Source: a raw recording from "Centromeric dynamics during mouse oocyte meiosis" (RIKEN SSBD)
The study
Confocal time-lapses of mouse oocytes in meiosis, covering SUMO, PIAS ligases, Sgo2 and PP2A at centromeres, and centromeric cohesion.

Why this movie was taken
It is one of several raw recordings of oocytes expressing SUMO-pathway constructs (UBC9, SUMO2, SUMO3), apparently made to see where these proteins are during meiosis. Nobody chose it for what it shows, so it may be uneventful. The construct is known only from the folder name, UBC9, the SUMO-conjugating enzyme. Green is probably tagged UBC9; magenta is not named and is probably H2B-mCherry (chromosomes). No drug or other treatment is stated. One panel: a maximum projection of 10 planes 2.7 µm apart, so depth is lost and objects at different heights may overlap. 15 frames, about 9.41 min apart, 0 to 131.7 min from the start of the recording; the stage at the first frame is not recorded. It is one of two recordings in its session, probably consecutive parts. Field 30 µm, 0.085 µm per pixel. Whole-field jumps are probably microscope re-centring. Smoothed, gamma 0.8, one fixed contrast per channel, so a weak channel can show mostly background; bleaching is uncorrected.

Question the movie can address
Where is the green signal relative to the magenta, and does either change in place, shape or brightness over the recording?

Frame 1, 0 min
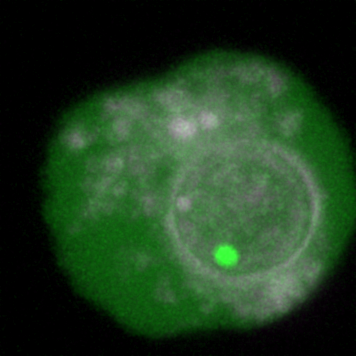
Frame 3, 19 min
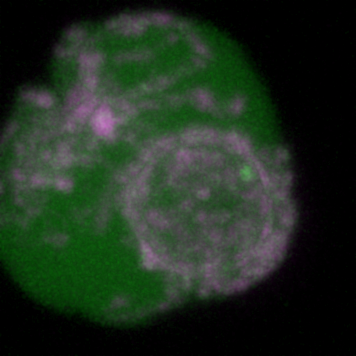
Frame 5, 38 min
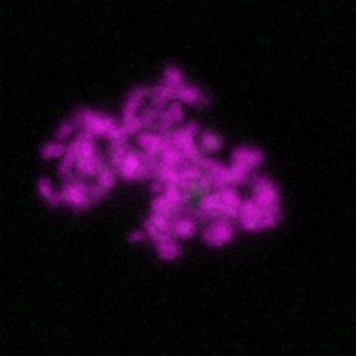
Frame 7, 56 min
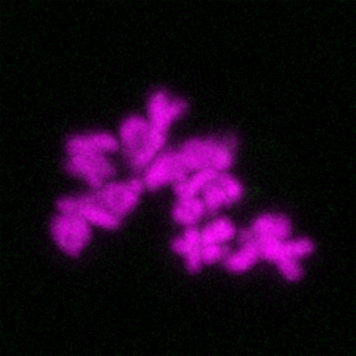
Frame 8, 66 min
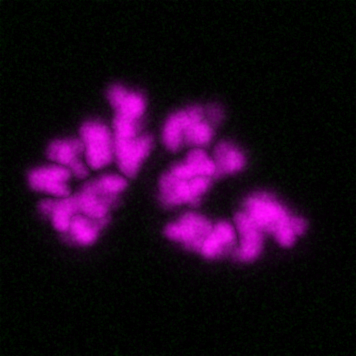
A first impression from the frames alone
A UBC9-rich nuclear body is lost while the nuclear edge still confines UBC9. Seen: one very bright round body at 0 and 9 min is absent at 19 min, when nuclear UBC9 still ends sharply at the nuclear edge. It is round and shows no gradual dimming at 9 min, so the loss falls within one 9.4 min interval. It also shifts by roughly 1 µm relative to the ring between 0 and 9 min. Known: kinases active around meiotic resumption can dissolve condensates, and mouse oocytes normally lack PML bodies. Inference: this is a condensate or other nuclear body that dissolves before envelope breakdown, possibly through phosphorylation. The notes record similar body loss in a second UBC9 oocyte. Overexpression could have created the body, and loss by depth is not excluded here.

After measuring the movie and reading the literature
Bright UBC9 nuclear bodies shrink as meiosis restarts
In five of five mouse egg cells restarting division, bright nuclear bodies containing the SUMO-attaching enzyme UBC9 (two cells) or SUMO2/3 (three cells) dimmed or vanished in the last frame, taken about every nine minutes, in which the nucleus was still bounded, although in the UBC9 cells the whole nucleus was already losing green signal.

Some tests cannot be run here: there is no marker for the body, no kinase inhibition, no separate focal planes and no faster sampling. One test went against the claim: in UBC9 L29 the bodies fall no more clearly than the nucleus as a whole.

In the main UBC9 oocyte one saturated round body, 2.3-2.4 µm, lies over the nucleolar region at 0 and 9 min. At 19 min it is gone from that place. A 1 µm spot appears about 5.6 µm away, where nothing comparable was before. It may be the same body, shrunken and moved, so peak loss is 61% or more, and complete loss is not shown. The nucleus is still sharply edged, but nucleoplasmic green is down 22% and chromatin-linked green 40%. The claim that the nuclear edge still confines UBC9 is therefore only half right.

Every other movie that starts with a nucleus agrees in timing: 5 of 5 oocytes, two UBC9 and three SUMO. Of 12 magenta-poor bodies, 7 are undetected or gone from their place in the last bounded frame, 4 are roughly halved and 1 falls by 30%. So the event is quick but often incomplete.

Could the projection make this? A single body could leave the imaged depth, and I cannot exclude that for the main movie. It is poor for several bodies changing together, and in SUMO3 L15 three bodies dim in place. Magenta total and sharpness did not fall with the main body's loss, against bleaching or focus. Saturation hides early dimming.

Leakage alone could explain L29. It does not easily explain L27 or SUMO3 L13, where bodies fall more than the nucleoplasm, and it fails in SUMO3 L15 and SUMO2 L23, where the nucleoplasm rises. For SUMO in those 2 of 5 oocytes, body loss comes before leakage; for UBC9 the order is open.

Cause and identity are inference. The nearest paper opened reports Ubc9 in large SC35-positive speckles of mouse oocytes after transcriptional repression. Late oocytes hold few large rounded speckle droplets, and speckles dissolve in somatic mitosis (cited). But the first of these also finds SC35 compartments missing from unstressed late oocytes, and overexpression could create such bodies. Release of UBC9 or SUMO from a body that itself persists would look the same.

What is left as possibly new is the live timing. I found neither the source paper nor a report of this timing, and the key 2008 UBC9 paper could not be opened. I score it as a real, modest, new case of a known kind, from one experimental date.

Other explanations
1. Passive fall as nuclear UBC9 leaks out: sufficient for L29; insufficient for L27 and L13 unless the body-nucleoplasm relation is non-linear; contradicted in L15 and L23 (2 of 5), where nucleoplasm rises. About 20% as the main cause in the UBC9 movies. 
2. Loss by depth: the stack spans about 24-27 µm for a nucleus about 25 µm wide. Possible for the single main body (about 10%). For the set under 3%: several separate bodies change together and L15's stay visible but dim. 
3. Client release without scaffold dissolution (for example altered SUMO conjugation): not distinguishable here, about 30% within the favoured reading. 
4. Another body type or an overexpression aggregate rather than speckles: about 50% together. PML bodies are reported absent from mouse oocytes. 
5. Bleaching, focus, saturation or display: under 3%; magenta total and sharpness are kept. Saturation hides early dimming and makes peak losses underestimates.

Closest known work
Nearest paper opened: PMC9194678 (passages read). Same: Ubc9 accumulates in large SC35-positive speckles of mouse oocytes (on transcriptional repression), SUMO joins SC35 compartments under stress, PML bodies are absent. Differs: fixed cells, drugs or stress, no timing at breakdown in the passages read; and it says SC35 compartments disappear in unstressed SN oocytes, which counts against speckle identity. Left as possibly new: live timing of UBC9/SUMO body loss relative to nuclear dispersal. 
PMC2714998 (Ihara 2008; not openable; title only): UBC9 localises to nuclear speckles in mouse oocytes; may already cover maturation. 
PMC9424315 (passages read): live SRSF2-GFP droplets in SN oocytes, spherical and mobile; no loss timing found in the passages read. 
PMC11982682 (passages read): few large rounded SC35 bodies round the chromatin ring in SN oocytes; cites speckle dissolution in somatic mitosis. 
PMC8823707 (passages read): envelope barrier lost before lamina breakdown in chicken cells. 
PMC11503394 (passages read): envelope permeabilisation before breakdown, background.

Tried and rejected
First script failed on a missing module. Linear green-on-magenta fit mixed chromatin-linked green with bodies. Local excess with magenta penalty still listed some magenta-rich spots, so its summed body losses for L29, L13 and L23 are mixed; a check separates magenta-poor bodies and is used for the counts. Its fixed-threshold counts of 'poor' spots alone are unreliable: in L15 they give 1 to 4 depending on threshold at 19 min because bodies merge with surrounding signal, so I compared matched peaks. Magenta-rich spots also lose green in several movies, so loss is not exclusive to the bodies. My first submission said all bodies collapsed by two thirds or more; a check shows that is too strong. Mass balance (bodies feeding the nucleoplasm rise) is implausible by rough arithmetic. Late movie L28 gave no test.

